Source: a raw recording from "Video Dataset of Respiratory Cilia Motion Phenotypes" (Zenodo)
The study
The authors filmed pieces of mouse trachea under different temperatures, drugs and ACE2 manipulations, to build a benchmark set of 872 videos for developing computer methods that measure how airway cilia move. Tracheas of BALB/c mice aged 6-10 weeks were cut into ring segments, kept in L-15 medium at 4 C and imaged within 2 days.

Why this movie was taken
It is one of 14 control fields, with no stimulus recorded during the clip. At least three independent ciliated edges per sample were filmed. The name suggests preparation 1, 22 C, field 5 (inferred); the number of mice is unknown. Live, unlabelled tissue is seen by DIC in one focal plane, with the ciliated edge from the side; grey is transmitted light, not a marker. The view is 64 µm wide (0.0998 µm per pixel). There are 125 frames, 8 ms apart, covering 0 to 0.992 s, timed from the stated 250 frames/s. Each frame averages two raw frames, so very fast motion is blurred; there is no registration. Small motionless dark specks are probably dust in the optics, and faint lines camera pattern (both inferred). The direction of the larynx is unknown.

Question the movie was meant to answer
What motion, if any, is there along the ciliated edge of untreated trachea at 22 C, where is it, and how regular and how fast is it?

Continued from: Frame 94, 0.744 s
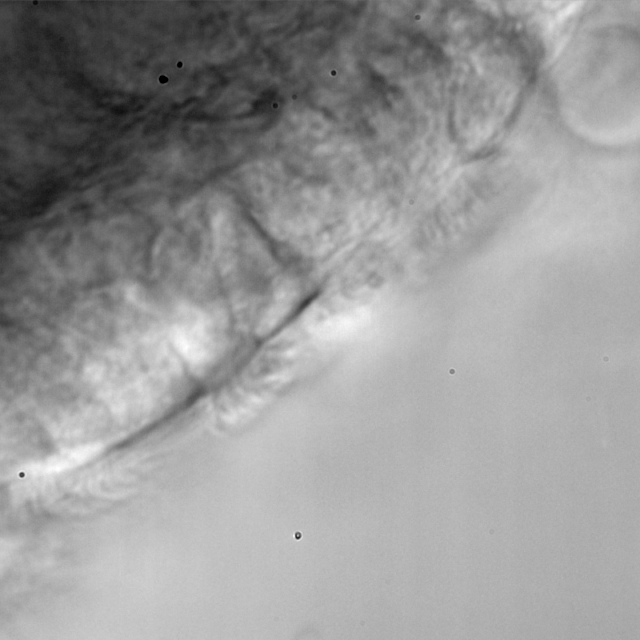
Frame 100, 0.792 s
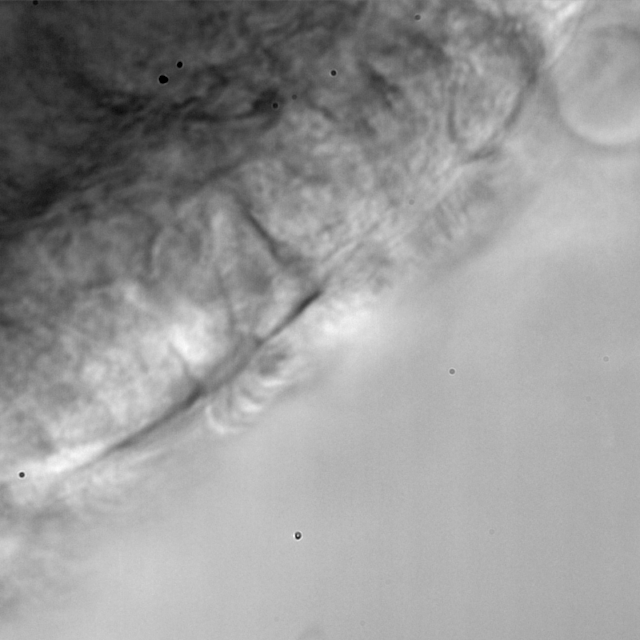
The tuft's cilia curl into rounded hooks as its far end starts a third excursion away from the bright patch. Their short oblique strands separate and begin to curve by 0.752-0.760 s, and the end away from the patch forms broad hooks by 0.768-0.776 s. By 0.792 s about five evenly spaced hooks have tips curving toward the patch. Rounded hooks were also present near 0.660 and 0.720 s, but the tuft as a whole was arranged differently then; it now resembles its states at about 0.216 and 0.500-0.512 s, when the far end was also moving out. Those times are spaced by roughly 280-290 ms, so the hooks mark steps within a cycle near 3.5 Hz and not separate beats.

Movement in the tuft from about 0.73 s is mainly away from the patch with tips trailing, which suits a recovery stroke. Beyond the smooth border, the cilia's comb disperses as the tuft hooks: coarser, more upright dark strands stand at its far end by 0.760-0.776 s, then fade. The alignment shared at 0.744 s therefore did not last, as expected if the two stretches keep different rhythms. The cell bodies stay still.

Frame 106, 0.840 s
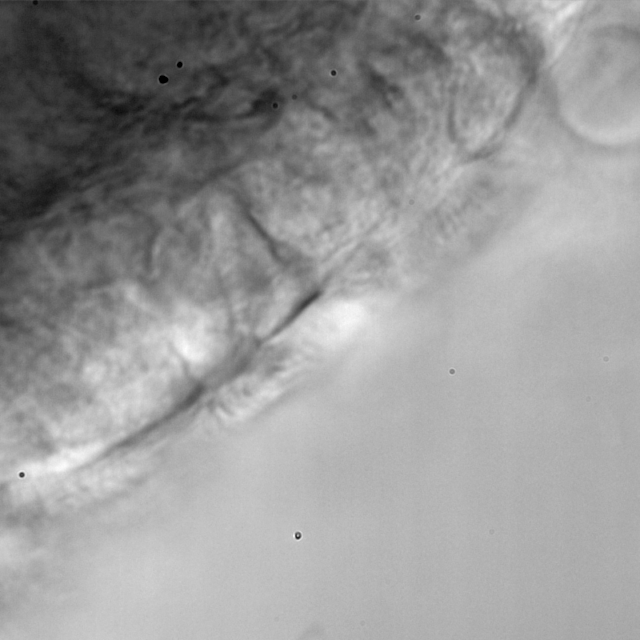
The tuft's far end reaches its third outer limit and the cilia fold down toward the bright patch. The hooks open by about 0.808 s into more evenly spaced, nearly parallel strands, lose definition at 0.816 s and become a compact, partly hooked group by 0.824 s. By 0.840 s the distal parts lean toward the patch under a smooth outer edge, with short strands still visible near the border. The far end changes rapidly through about 0.79-0.83 s, as it did near 0.20-0.26 and 0.48-0.53 s; once per cycle, these bursts put successive turns some 270-300 ms apart.

The whole tuft now matches its state at about 0.576 s, 264 ms earlier, which keeps the beat near 3.5-4 Hz. A turn at the outer limit followed by lowering toward the patch would suit the start of an effective stroke, and fast parts may be blurred, so direction stays tentative. Beyond the smooth border, the cilia form faint oblique strands by 0.832-0.840 s as the tuft folds, so these stretches are probably beating out of step.

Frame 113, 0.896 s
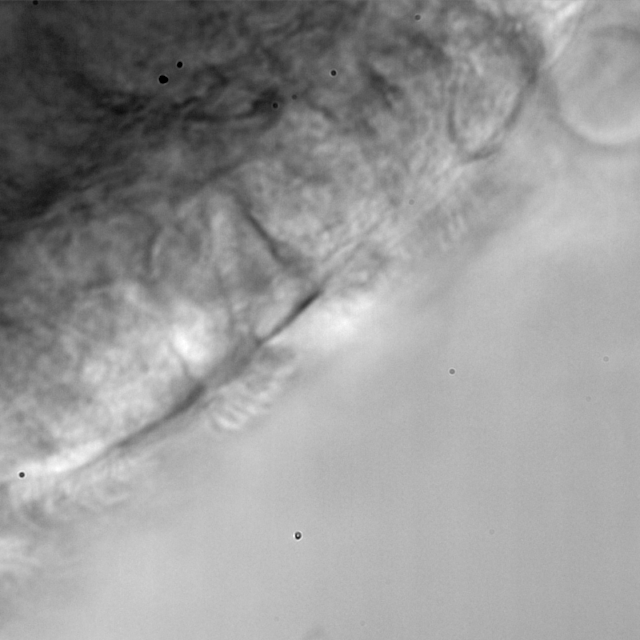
The tuft's cilia rise out of their low phase and rebuild an even comb within about 40-50 ms. Their short strands hook by 0.848-0.856 s, then crowd into a coarse, compact group at 0.864 s. By 0.880 s they are separate and nearly parallel, and by 0.888 s about six groups curve together toward the bright patch. The same rise out of a low phase led to the hooked pose near 0.640 s, 256 ms earlier, which the tuft now matches well; the comb of 0.744 s was arranged differently. The beat therefore stays close to 4 Hz through a further cycle.

Beyond the smooth border, the cilia also form fine, curved strands from 0.880 s, about 144 ms after their comb at 0.744 s, which strengthens a rhythm near 7 Hz in that stretch. Its second near-coincidence with the tuft needs no coupling: two stretches with such different rates will match in posture from time to time. Striations sharpen toward the round body as well. Stroke direction is not settled by this interval.

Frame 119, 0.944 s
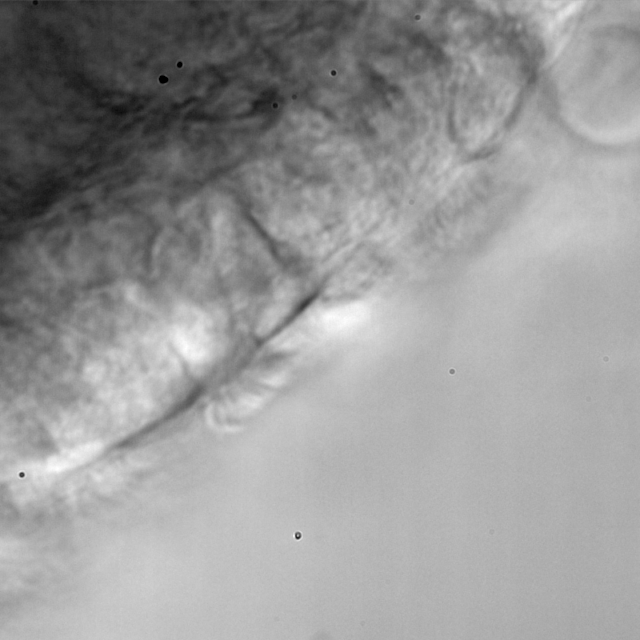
The tuft's cilia curl, open and lean over toward the bright patch, running through another stretch of their slow cycle. The comb rounds into broad hooks by 0.904-0.912 s, and by 0.920 s these have loosened into blurred, splayed strands. From 0.928 s the strands realign, leaning toward the patch, and by 0.944 s the patch-side groups merge into smooth, oblique bundles while the opposite end curls. The change at the far end is gradual, no quicker than its average over the clip so far, so the loosening of the hooks is not a sudden stroke.

Higher up, several faint traces about 5-6 µm above the border cross toward the patch between about 0.90 and 0.94 s, covering some 7 µm in roughly 40 ms. They resemble the high trace near 0.25-0.28 s and are faster than the tips seen moving away, so an effective stroke toward the patch remains the better, still tentative, reading. The tuft's closest earlier match is 0.712 s, 232 ms before, so timing and shape vary between cycles.

Beyond the smooth border, the cilia sharpen into upright, curved strands by 0.904-0.912 s, then lose definition, and the striations toward the round body fade. Both stretches therefore probably keep beating, above still cell bodies.

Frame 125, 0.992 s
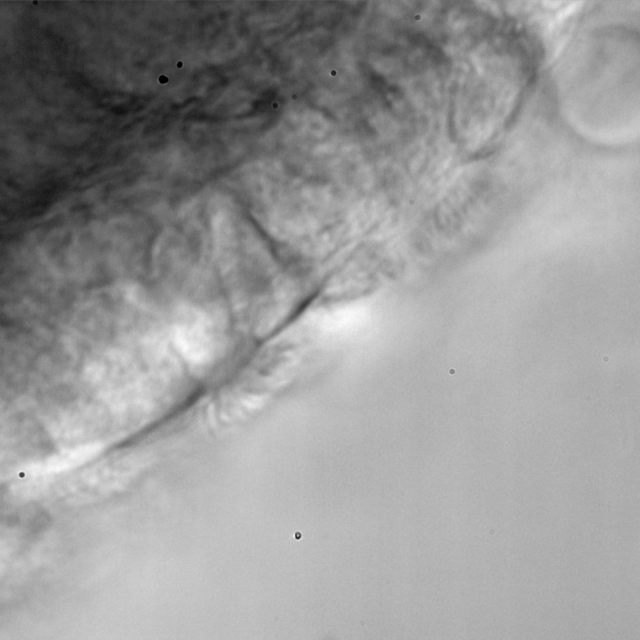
The tuft's cilia pass from hooks to separate strands once more, so beating persists to the end of the second. Groups at the end away from the bright patch stay curled until 0.960 s, then loosen gradually over about 20 ms into straighter, fainter strands while patch-side groups remain bundled. Separation then spreads, and by 0.992 s about six narrow strands stand nearly parallel. No burst of motion accompanies this opening, so it is a slow change of shape and not a stroke by itself.

The whole tuft now matches its state at about 0.752 s, 240 ms earlier. Across the second its poses have recurred about every 230-290 ms, most often near 265 ms, so the tuft has completed between three and four beats at roughly 3.7 Hz. Striations sharpen toward the round body, and a dark patch returns to the fringe beyond the smooth border, consistent with beating there too. Untreated trachea at 22 °C thus keeps several ciliated stretches active above still cells, each probably at its own pace, with only passing matches between them.

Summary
Multiciliated cells of the mouse tracheal lining bend their cilia by dynein-driven microtubule sliding, which in other work moves fluid and mucus toward the larynx. Here one in-focus tuft, about 10 µm long, beat throughout 0-0.992 s while the cell bodies stayed still. Its whole pattern of bundles recurred every 230-290 ms, most often near 265 ms, so it beat at about 3.7 Hz and completed between three and four cycles. Hooks and combs appeared at several phases of each cycle; combs about 100 ms apart were different poses. Its far end reached its outer limit near 0.25, 0.52 and 0.81 s, where it also changed fastest.

The two ends of the tuft were not in the same phase: its outer reach fell first on the side near the bright patch and about 65 ms later at the other end. Other stretches kept different rhythms: about 4.5 Hz where the tuft meets the patch, 5.7 Hz toward the round body and 7 Hz beyond the smooth border. Faint bodies drifted steadily through the lumen, partly along the epithelium and mostly away from it, so net flow is plausible, but its source is unknown.

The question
The movie answers most of this. Untreated cilia clearly beat at 22 °C, along most of the visible edge and most clearly in the tuft; the smooth border moved least. The tuft is rhythmic in timing, with cycles varying by some 10%, but less regular in shape. Its rate is about 3.7 Hz, and the other stretches lie at roughly 4.5-7 Hz, the defocused ones less certain. Two other control fields, m1_22_3 and m1_22_7, also show clear stretches near 4-4.5 Hz, so this tuft is not exceptional. Freshly prepared mouse trachea in the same medium beat at 12.6 Hz at 22-24 °C in other work (PMC4199259). Storage at 4 °C might explain the slower beat, but the time scale here rests on the stated frame rate, so that should be checked first. Stroke direction is only tentative; metachronal wave direction and differences between mice remain unanswered.

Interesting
First, neighbouring ciliated stretches beat at different rates, so their shared postures at 0.744 and near 0.888 s, one period of the faster stretch apart, are probably coincidence. Confidence is good that the rates differ, lower for their exact values out of focus. Longer recordings could show whether rates differ between cells or drift together, and higher viscosity whether stronger coupling locks them.

Second, the stroke may point toward the bright patch. Bent tips moved away from the patch at about 60-80 µm/s with their ends trailing, while a few faint traces higher up crossed toward it at about 140-180 µm/s (near 0.25-0.28 and 0.90-0.94 s). Confidence is low, because the traces are few and bundles overlap. Unaveraged imaging at 500 frames/s or more, with sparsely labelled cilia, would test this.

Third, lumen bodies drift at about 9 µm/s. Their path leads more away from the epithelium than along it, so it could be bulk chamber flow rather than transport by this tuft. I am fairly sure of the drift, unsure of its cause. Tracer beads at several heights, before and after stopping the cilia, would test this.

